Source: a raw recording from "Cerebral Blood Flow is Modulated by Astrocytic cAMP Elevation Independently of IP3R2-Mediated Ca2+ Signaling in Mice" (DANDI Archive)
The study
The authors ask whether a rise in cAMP in astrocytes, which wrap the brain's blood vessels, changes vessel diameter, and whether that needs calcium release through IP3R2. Mouse cortical astrocytes express bPAC, a bacterial enzyme that makes cAMP under blue light, delivered by AAV.

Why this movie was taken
It is one of a collection of recordings comparing IP3R2 wild-type and knockout mice after blue light; it was not chosen for what it shows and may be uneventful. Here: an awake male IP3R2 wild-type mouse with bPAC, about 15 weeks old, somatosensory cortex from above. Albumin-mScarlet labels plasma, so surface vessels are bright; cAMP and calcium are not shown. Left: fluorescence. Right: smoothed change from the first 14 s, black -5% to white +5%, grey none. Bright lines along both walls mean widening, dark lines narrowing, one of each movement. Blue light is on at 14.2-15.2 s; its leak into the camera can dim all vessels then. The clip is an excerpt, 0-89.4 s, 150 frames 0.6 s apart, each averaging 3 raw frames. Small sideways shifts were corrected and broad brightness changes divided out. Slow, even brightening of vessels can come from background bleaching. Scale not recorded.

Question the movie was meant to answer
Does the width of the surface vessels change after the blue-light pulse and, if so, in which vessels, in which direction, when and for how long?

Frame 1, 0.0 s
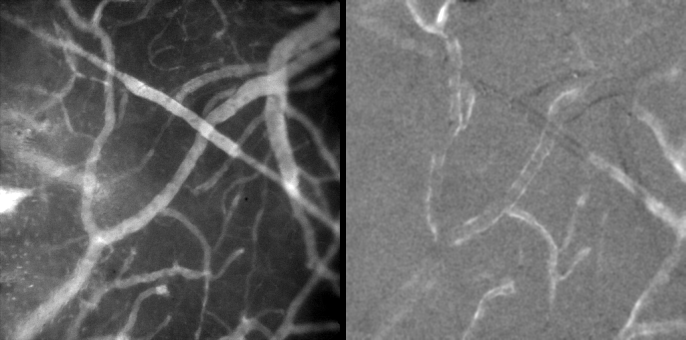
The system is the neurovascular unit of an awake mouse's somatosensory cortex. Pial arteries spread blood over the surface and send penetrating arterioles down into the tissue, while veins drain it. Arterial smooth muscle sets diameter through its calcium and contractile tone. Neurons, endothelium and astrocytes, whose endfeet wrap vessels inside the cortex, can all adjust that tone. Albumin-mScarlet fills the plasma, so the lumen is visible but the muscle and astrocytes are not. At 14.2 s, blue light will activate bPAC to make cAMP in the astrocytes; with IP3R2 intact, their store calcium release also remains available.

No stimulus has been given yet, but the vessels are not at rest. The long curved vessel carries bright lines along both walls, as does the vessel it joins, so both are slightly wider (about 3-7%) than their own 14 s average; a sideways shift would brighten only one wall. The thin side branch and several blunt-ended twigs, probably arterioles turning downward, are brighter too. I take these for arteries, because spontaneous vasomotion is mainly arterial. The straight crossing vessel is 6-9% wider only along its narrow far stretch, so it may be a separate, compliant vessel, perhaps dural. Any later response must therefore exceed this moving baseline.

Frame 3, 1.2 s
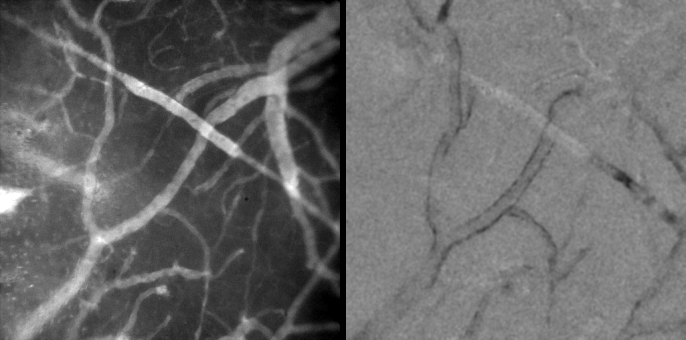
The arteries have swung from slightly wider than their baseline average to slightly narrower, still 13 s before the light. The paired bright wall lines on the long curved artery vanish by 0.6 s and are dark on both sides at 1.2 s, and the vessel it joins, the thin side branch and the twigs follow together. The swing is about 7% of width in the curved artery and nearly 20% in the thin branch. The large draining trunks show little matching change, which argues against a whole-field focus shift and supports my artery labels.

Such a fall fits smooth muscle regaining tone at the end of a small dilation whose start the clip does not show. Mouse pial vasomotion covers about 0.05-0.25 Hz (PMC12361817), so part of a cycle can pass in 1-2 s. Heartbeats are too fast to survive the averaging within each frame, though breathing or a body movement could add to it.

The straight crossing vessel follows its own timing: its narrow far stretch stays wide at 0.6 s, then narrows by about 3-6% at 1.2 s while the thicker stretch before it brightens, as if blood backs up there.

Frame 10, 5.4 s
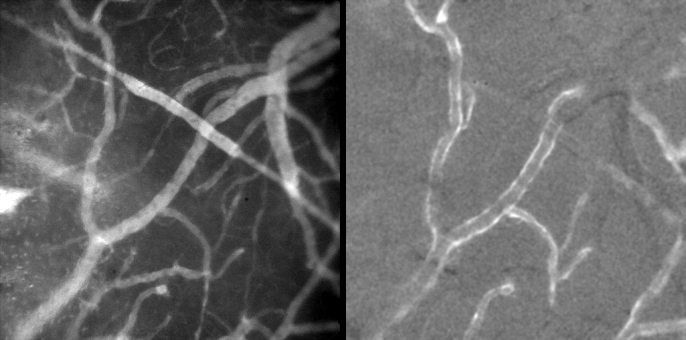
The arterial tree stays near or slightly below its average width for several seconds, then dilates, still about 9 s before any light. The curved artery is about 4-7% narrow through 4.2 s. At 4.8 s its dark walls only fade, but the thin side branch and its twigs are already slightly wide; by 5.4 s the curved artery, the artery it joins and the small vessels have bright lines on both walls, with the curved artery about 8-9% and the thin branch about 16% wider than average.

The small branch therefore leads its parent artery by a fraction of a second. A systemic pressure pulse should reach the large artery first, so this order favours relaxation that starts in small arterioles and spreads upstream; stimulus-evoked dilation is known to travel that way along pial arteries (PMC7481125). Arousal or a small body movement is a likely trigger, but behaviour is not recorded. The large draining trunks do not widen with the arteries; one tributary's earlier single bright edge is more like slight displacement.

The straight crossing vessel's far stretch narrows at 1.8 s and widens again by 2.4 s, out of step with the arteries. One frame cannot show how long the arterial widening lasts.

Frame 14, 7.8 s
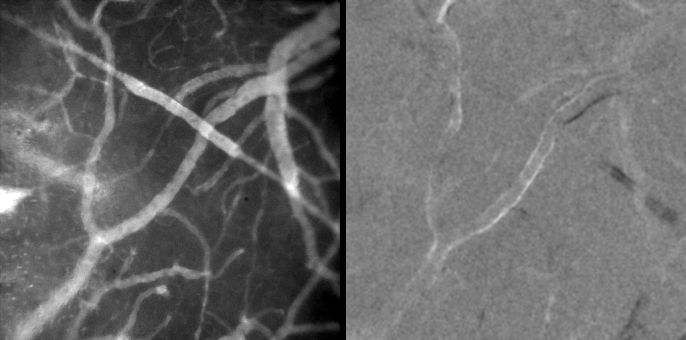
The arteries hold their spontaneous widening briefly, then return toward baseline, still more than 6 s before the light. The curved artery and the artery it joins peak at 6.0 s, about 12-17% wider than their average, and fade stepwise from 6.6 s. By 7.8 s the thin branch and blunt-ended twigs are back to average, while the curved artery remains slightly wide on both sides.

The widening therefore lasts over 2 s, with a fast rise and slower decline. That is far too long for a single heartbeat and fits brief smooth-muscle relaxation followed by recovering tone, though a longer pressure change during movement or altered breathing remains possible. The small vessels, which widened first, also recover first; small residual changes are harder to detect there, but the same order on the rise suggests that they really run ahead.

The large trunk beside the curved artery's upper end darkens along one wall only, suggesting slight displacement rather than narrowing. The straight crossing vessel's far stretch turns from wide to about 3-5% narrow by 7.8 s, so its dark patches come from narrowing of a thin vessel more than from changed blood content or focus.

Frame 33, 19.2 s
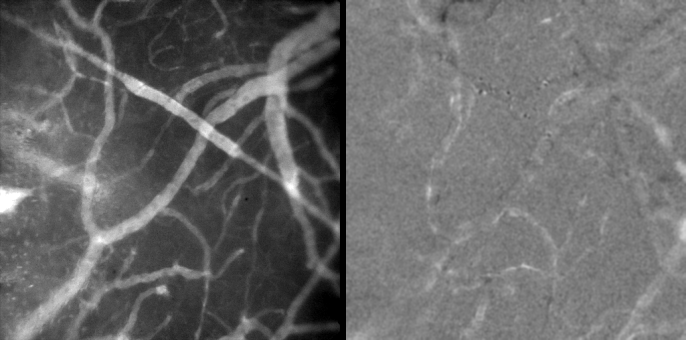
Four seconds after the blue light ended, the arteries show no response I can separate from their resting movement. The curved artery and its thin branch narrow at 9.6 s, widen by a few per cent at 11.4 s and narrow again at 13.2 s, all before the pulse. Afterwards they continue similarly: 2-7% wider at 15.0-15.6 s, faintly dark-walled at 17.4 s, and at 19.2 s only 1-4% wider, without continuous paired wall lines. The small rise just after the pulse matches the one at 11.4 s. bPAC has probably begun making cAMP, but that is not visible here, and any vascular effect would still need signalling from astrocyte to smooth muscle.

The draining trunks stay almost unchanged through these swings, so a shared focus change is unlikely and the small changes are mainly arterial; the trunks' brief dimming during the pulse comes from the light leak. A short branch crossing the lower end of the thin artery stays bright from 15.6 s, about 2% wider, but this slow change began before the light, so I would not call it a response yet.

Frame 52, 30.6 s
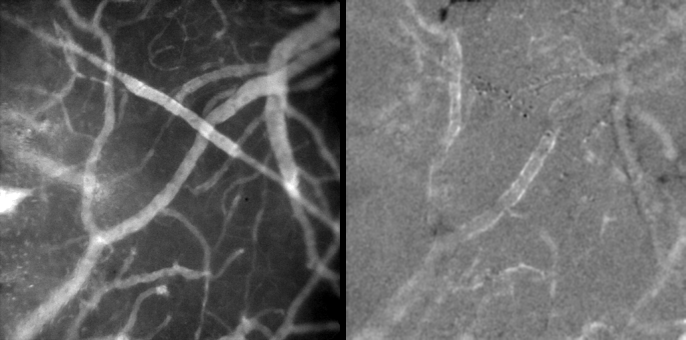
The arteries stay close to their resting width, mostly 1-6% below average, and then begin a brief tree-wide dilation about 15 s after the light. The swing at 25.2 s is only a few per cent, followed by slight narrowing to 28.8 s. At 29.4 s the thin side branch and twigs are already wider; at 30.0 s the whole tree is, by about 5-9% in the curved artery and 10-13% in the artery it joins and the thin branch. By 30.6 s the thin branch is nearly back, while the middle of the curved artery still shows paired bright lines.

The unevenness at 30.6 s is thus a stage of recovery, with the small branch leading both ways, which fits relaxation spreading upstream from small arterioles. The size does not exceed that at 5.4-6.0 s, so astrocyte cAMP cannot be credited.

The large trunk darkens along both edges from about 29.4 s, and its lower continuation is about 3% narrower, so the draining side is changing too. The short branch is 2-3% wider, with both edges very slightly outward. The straight vessel's far stretch narrows about 7% at 23.4-24.0 s while its thicker stretch brightens, then widens about 10% at 25.2 s.

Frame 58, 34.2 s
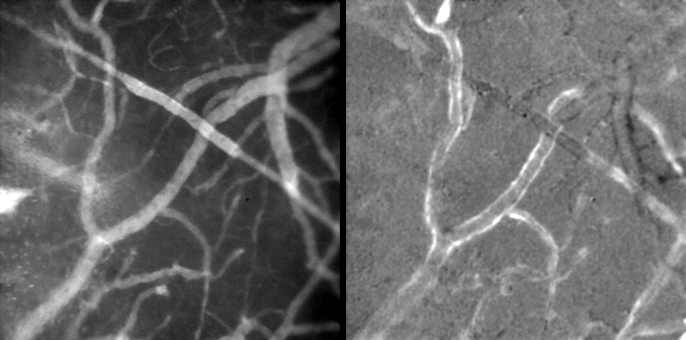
The draining trunk narrows, and then the arterial tree dilates together about 19 s after the light. The brief widening at 30 s is gone by 31.2 s, and the arteries are 2-7% narrow at 32.4 s. Meanwhile dark lines sharpen along both edges of the trunk, and its lower continuation is about 5-6% narrower at 32.4-34.2 s. From 33.6 s the arteries widen, the thin side branch again ahead, and by 34.2 s the curved artery is 10-14%, the artery it joins 14-17% and the thin branch about 19% wider than average.

The trunk's narrowing comes first, so swelling arteries did not simply squeeze it. In awake mice, running causes an early fall of blood in large draining veins before local inflow rises, perhaps through raised intracranial pressure (PMC11931294). A movement or arousal here would explain both steps, but behaviour is not recorded. Smooth-muscle relaxation aided by astrocyte cAMP is possible as well; a similar abrupt widening occurred at 5.4 s, before light, so size and duration will matter.

The straight vessel's far stretch widens with the arteries, by about 9% at 34.2 s. The short branch is unchanged at about 2% wide.

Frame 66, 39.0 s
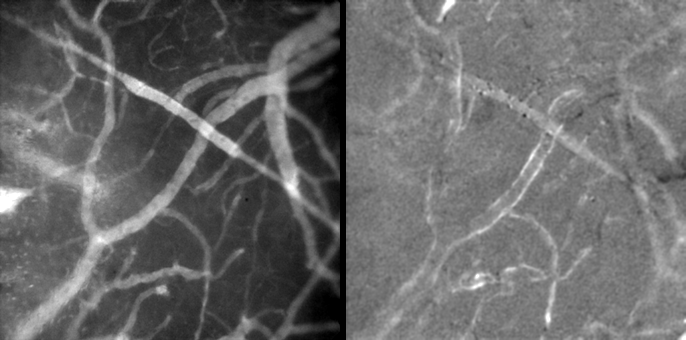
The arteries complete the largest dilation so far, peaking about 20 s after the light and then partly recovering. At 35.4 s the curved artery is 21-24%, the winding artery meeting it about 26% and the thin side branch 24% wider than average, roughly twice the size of the widening before the light. The dilation then fades over about 3 s, with a tree-wide dip at 36.6 s and rebound at 37.2 s; at 39.0 s the arteries are still 6-11% wide.

Its size and persistence favour a real loss and return of smooth-muscle tone over a pressure pulse alone. Astrocyte cAMP could contribute, but running dilates pial arteries by a similar amount, about 20%, in other awake mice (PMC4181491), and one episode cannot decide.

A second, slower change appears: the short branch crossing the thin artery widens from about 1% at 34.8 s to 8% at 39.0 s, both edges moving outward, so this is not displacement. Its lag suggests a small vein filling after the arteries open, though its identity is uncertain. The trunk's lower continuation regains its width. The straight vessel's thicker stretch darkens while its far stretch widens 11-12% at 35.4-36.0 s, as if it empties more easily; the reverse follows.

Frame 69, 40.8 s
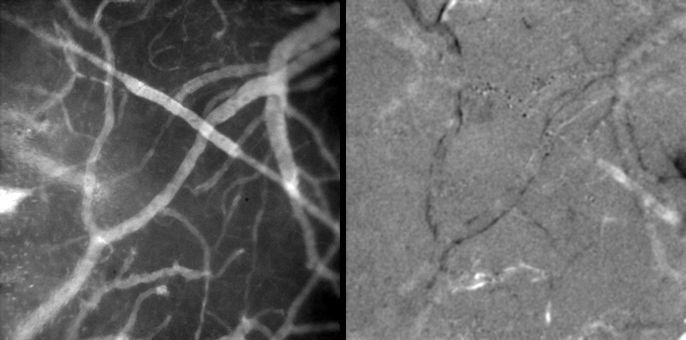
The arteries end their dilation and pass below their average width, about 24 to 26 s after the light. Most of the curved artery's bright wall lines vanish by 39.6 s, when the thin side branch and winding artery already look faintly dark. Only a short middle stretch stays wide at 40.2 s, and by 40.8 s dark lines run along the winding artery and the lower curved artery, more strongly on one wall.

The staggered order, with the thin branch ahead, fits smooth muscle regaining tone first in the small vessel. So abrupt a collapse, about 7% of width in one 0.6 s step, leaves room for falling pressure or brain movement as well. The narrowing is no deeper than the dips before the light, so it is a return to resting tone and no evidence of constriction by astrocyte cAMP; it does argue against a sustained arterial dilation so far.

The short branch behaves differently: it stays about 8% wider on both edges while the arteries narrow, so its widening outlasts theirs, as expected of a small vein but not of displacement. The straight vessel's thicker stretch is bright at 39.6-40.2 s and fades as its far stretch widens again at 40.8 s.

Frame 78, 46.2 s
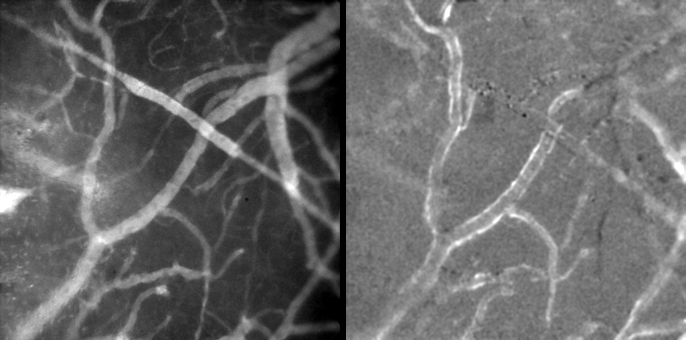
The arteries stay narrowed for about 4 s, then reverse into a new widening about 30 s after the light. The curved artery and thin side branch are narrowest at 44.4 s, about 8% and 15% below average. At 45.0 s the thin branch is already 7% wide while the curved artery is still narrow; by 45.6 s the upper winding artery follows, and by 46.2 s paired lines run along both arteries, 10-16% wider than average.

The small branch leads its parent by about half a second, which again fits relaxation spreading upstream from small arterioles better than a pressure pulse arriving through the large artery. Arousal or movement is a likely trigger. Astrocyte cAMP could favour relaxation, but this swing matches the one before the light in size.

Two vessels beyond the trunk widen by 7-9% with the same timing, so they are probably arteries too. The short branch keeps its width of about 6% above baseline throughout. The straight vessel's far stretch narrows at 42.0 and 44.4 s, for a frame or two each time, while its thicker stretch brightens, and it is wide again at 45.6 s. It may be a compliant vessel, perhaps dural, that is briefly constricted or compressed.

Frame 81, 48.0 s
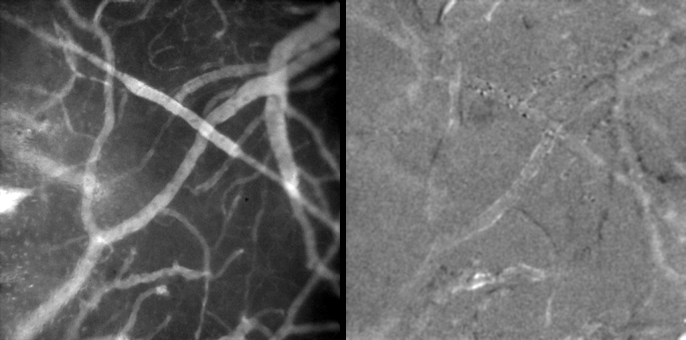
The arteries end this dilation almost as abruptly as it began, about 32 s after the light. Paired bright wall lines stay strong on the curved and winding arteries through 46.8 s, although the thin side branch is already fading. At 47.4 s the branch is about 5% narrower than average while the curved and winding arteries keep 4-5% of their widening, and by 48.0 s only the curved artery remains about 3% wide.

Lasting under 3 s, the episode is again not sustained dilation. The branch leads the recovery as it led the rise, which fits tone returning first in the smaller vessel; a passing pressure or movement change could add to the speed of the drop.

The two vessels beyond the trunk brighten and fade with the arteries, as expected if they are arterial. A thin vessel nearby darkens most at 47.4 s, perhaps from passing blood cells or depth. The trunk's lower continuation brightens diffusely as the arteries recover; without clear paired wall lines, I would not call that venous widening. The short branch stays 6-7% wider regardless, so its slower change is now independent of the arterial swings.

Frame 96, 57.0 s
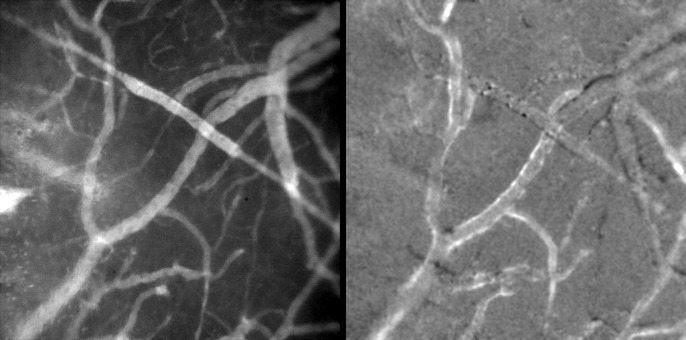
The arteries narrow for about 5 s and then reverse into another whole-tree widening, about 40 s after the light. Dark wall lines appear by 49.2 s on the curved and winding arteries and deepen to 6-9% below average at 51.0 s. They ease at 52.8 s and return by 54.0 s. At 54.6 s the thin side branch is already 5% wide and its twigs about 8%, while the larger arteries are still narrow; by 55.2 s the whole tree is 7-14% wide, and the arteries remain so at 57.0 s.

The small vessels again lead, so relaxation spreading upstream explains the start better than a pressure pulse. Arousal or movement could trigger it, and astrocyte cAMP could prolong it, but the swings still go both ways.

Two vessels beyond the trunk follow the same sequence, supporting my suspicion that they are arterial. The trunk's lower continuation fades as the arteries widen and narrows by about 3% from 54.6 s, reaching 5% at 57.0 s. That repeats, less strongly, the venous narrowing seen around 33 s and could reflect movement or a vein yielding space. The straight vessel's far stretch narrows at 54.0-54.6 s, its thicker stretch brightening, and widens about 9% at 55.2 s.

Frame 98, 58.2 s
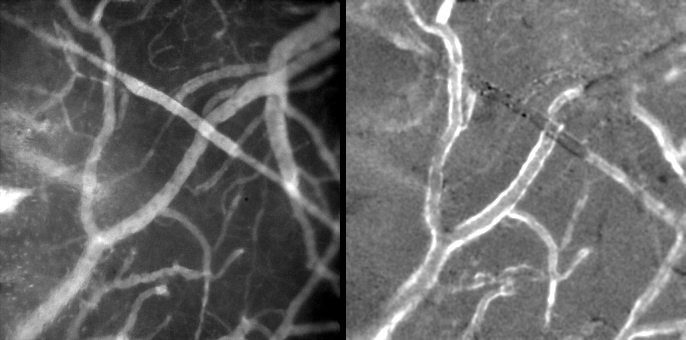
The arteries keep dilating, about 43 s after the light, and the widening that began by 55.2 s is now both stronger and more continuous. Between 57.0 and 58.2 s the curved artery goes from about 9% to 20% wider than average, the winding artery from 11% to 24% and the thin side branch from 11% to 23%, and bright lines spread along the larger artery where they meet. The blunt-ended twigs and the two presumed arteries beyond the trunk strengthen as well.

At least 3 s of progressive growth fits smooth muscle losing tone better than a pressure pulse alone. The size already exceeds the widening before the light and approaches the one at 35.4 s. Arousal or movement could drive this, and astrocyte cAMP might add to it; the size alone cannot separate them, because running causes dilations of this order in other mice (PMC4181491).

The straight vessel darkens along its whole thicker stretch, on both sides of the crossing, while its far stretch widens by about 10%. Easier emptening into the opened far stretch explains this better than local pressure from the artery beneath, though tilt could contribute. The venous trunk's lower continuation stays 2-5% narrow without narrowing further, so it does not simply yield more space as the arteries swell.

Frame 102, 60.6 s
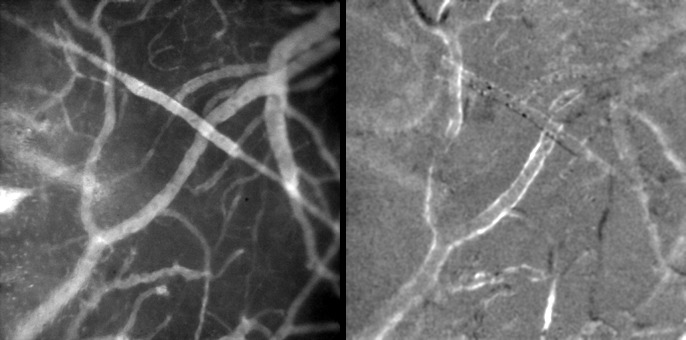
The arteries reach the largest dilation so far and then lose about half of it, around 45 s after the light. At 59.4 s the curved artery is 23-28%, the winding artery 28% and the thin side branch 29% wider than average, about twice the widening before the light. Bright lines weaken at 60.0 s, and by 60.6 s the thin branch is nearly at baseline while the curved and winding arteries are still 9-15% wide. The episode has now lasted more than 5 s and is not over, so it matches the one from 33.6 s in size and length.

The thin branch recovers first and the middle and upper curved artery last, as at 40.2 and 47.4 s. This repeated order fits smooth muscle regaining tone first in the small vessel. The branch's small lower end stays about 15% wide, so easier detection in large vessels cannot be the whole explanation, though depth may contribute. The winding artery's remaining brightness is mostly one-sided, and its upper end darkens, suggesting some displacement.

The straight vessel's thicker stretch is darkest at 58.8-59.4 s, when its far stretch is widest, and recovers as that closes. The thin vessel near the trunk darkens from 58.8 s and stays dark, perhaps because blood cells are displacing its plasma.

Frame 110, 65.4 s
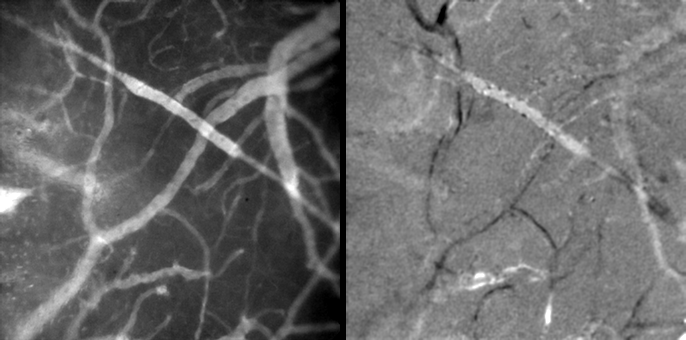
The arteries dilate once more within the same episode and then return to their resting width, about 50 s after the light. The curved artery is still 5-10% wide at 61.2 s, when the thin side branch is already narrow. By 62.4 s strong paired wall lines return along the curved artery, the winding artery, the branch and the presumed arteries beyond the trunk, at 9-19%. The surge is gone at 63.0 s and the rest fades by 65.4 s, so the larger arteries were wide for about 9 s from 55.2 s, their longest dilation so far. The thin branch narrows ahead of the upper curved artery, and by 65.4 s most of the tree is dark-walled, no deeper than the dips before the light apart from the branch. Tone has returned, so astrocyte cAMP is not holding the arteries open.

The short branch takes a second slow step, from about 7% wide at 57.6 s to 11% by 63.6 s, and stays there as the arteries close, which fits a small vein filling after them.

The straight vessel's far stretch narrows at 61.2-61.8 s and again at 65.4 s, its thicker stretch brightening by 6-7% at 61.8 and 65.4 s, as if blood backs up behind it. The trunk's continuation brightens after the surge without widening.

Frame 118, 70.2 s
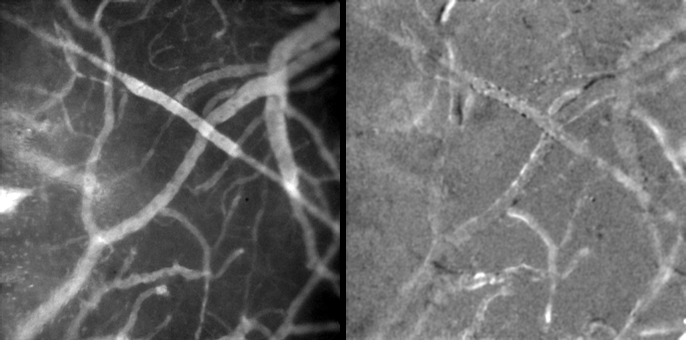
The arteries hold their narrowing for about 4 s, then widen again about 55 s after the light. Both walls of the winding artery stay dark through 68.4 s. On the curved artery the darkening becomes mostly one-sided, while the thin side branch gains one bright and one dark edge, so a small brain shift adds to genuine narrowing. At 69.6 s the twigs of the thin branch and the presumed arteries beyond the trunk begin to widen while the curved artery is still dark; by 70.2 s the thin branch is 10% wide and the curved artery only 2-5%. Smaller vessels appear to relax first, as in the earlier dilations, and a movement or arousal could be the trigger. This repeats the resting pattern rather than showing a lasting effect of astrocyte cAMP.

The short branch stays 10-12% wide through the arterial narrowing. The straight vessel's bright stretch switches toward its far end at 67.2 s, when that end is 6-8% wide, and back by 67.8 s while the arteries stay narrow, so arterial compression cannot explain its changes. The trunk's lower continuation again dims as the arteries widen, but its width does not change, so this is not evidence that it yields space.

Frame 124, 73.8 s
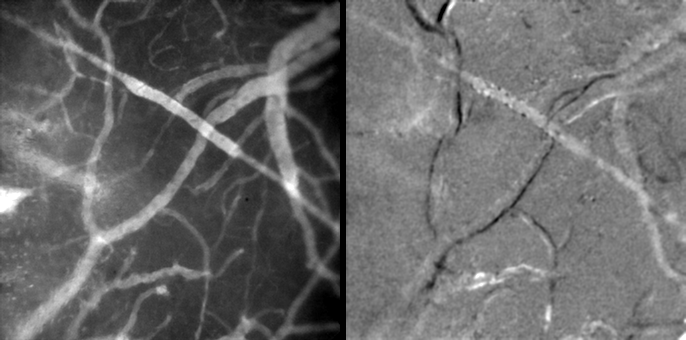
The arteries complete another brief dilation and return to their earlier narrow level by about 59 s after the light. The whole tree is widest at 70.8 s, at 7-15%, with paired bright wall lines on the curved and winding arteries. It weakens by 71.4 s, and at 72.0 s the thin side branch is already dark-edged while the upper curved artery stays slightly bright. A surge of about 2 s, no larger than the one at 6.0 s, fits resting vasomotion or a movement transient better than lasting relaxation driven by astrocyte cAMP.

The thin branch leads recovery again, but the small presumed arteries beyond the trunk are still faintly bright at 72.0 s, so vessel size alone does not set the order. By 73.8 s the winding artery is dark-walled, but the curved artery darkens mainly along one wall and the thin branch has one bright and one dark edge; displacement therefore exaggerates the narrowing.

The main draining trunk is about 3% wider than its average from 70.8 to 73.2 s, and the short branch remains 10-11% wider, so a small, slow venous filling may follow the long arterial dilation. The trunk's lower continuation brightens from 72.0 s without widening, and the straight vessel brightens too, so depth or background may contribute.

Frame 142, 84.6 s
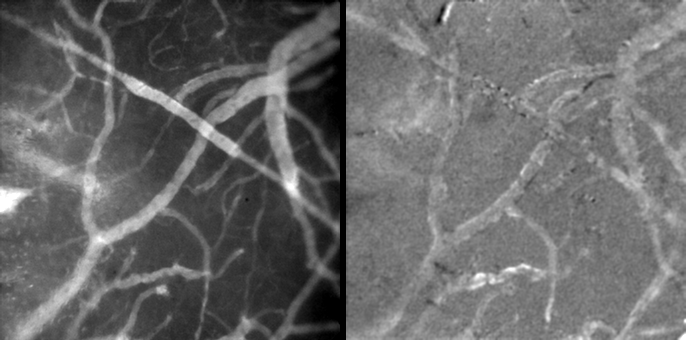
The arteries spend about 9 s mostly narrowed, then swing back to a mild widening about 69 s after the light. The curved artery lies only 1-4% below its average and the winding artery 5-8%, about the level of the dips before the light. Around 77.4-78.0 s the thin side branch and the presumed arteries beyond the trunk widen by 4-7% and the curved artery loses its upper dark wall, but by 79.2 s both the thin branch and winding artery are dark-walled again, so this was only a brief transient. The narrowing eases by 82.8 s. Much of the curved artery's darkening is along one wall, so displacement exaggerates the return of muscle tone.

At 84.0-84.6 s the upper curved artery and thin branch are about 3% wide and one presumed artery beyond the trunk 8-9%, while the winding artery stays at or below average. The draining trunks look bright as well, but they had brightened slowly before this, so background probably explains them. A lasting arterial dilation from astrocyte cAMP is still not evident, whereas the short branch remains about 9% wide.

The straight vessel's far stretch is about 7% narrow, with paired dark edges, at 81.0 s while its thicker stretch stays bright, suggesting brief constriction or local compression, though not by widened arteries.

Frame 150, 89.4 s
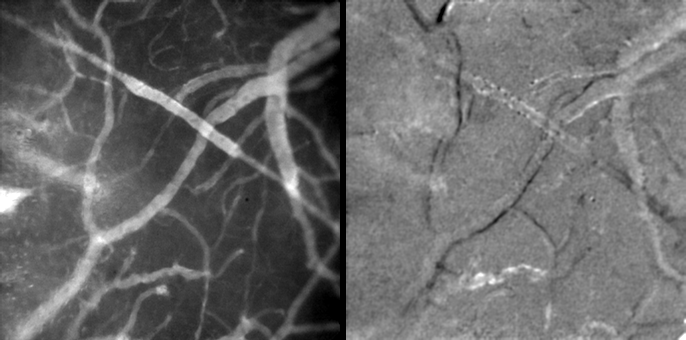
The arteries fall back to their narrow resting level and stay there to the end, 74 s after the light. The small widening at 84.6 s is gone by 85.2 s. Paired dark wall lines persist on the upper winding artery, 6-8% below its average, which fits maintained smooth-muscle tone. The curved artery, 1-4% below average, darkens mainly along one wall, so slow displacement exaggerates its narrowing. These levels match the dips before the light.

The straight vessel's far stretch darkens at 85.2, 87.6 and 89.4 s and lightens at 88.8 s. With the arteries steadily narrow, this fits brief local narrowing, active or by compression.

Overall, the arteries dilated for about 1 to 9 s at a time and always returned. The two largest dilations, 23-28% in the curved and winding arteries, came about 20 and 44 s after the light and were twice the 12-17% seen before it. Running alone produces dilations of that order in other mice (PMC4181491), so astrocyte cAMP may have enlarged them but cannot be credited from this recording. The lasting changes were outside the arteries: the short branch, probably a small vein, widened in two steps after the two dilations and is still about 8% wide, while the trunk's lower continuation had narrowed before the first. No sustained arterial dilation appeared.

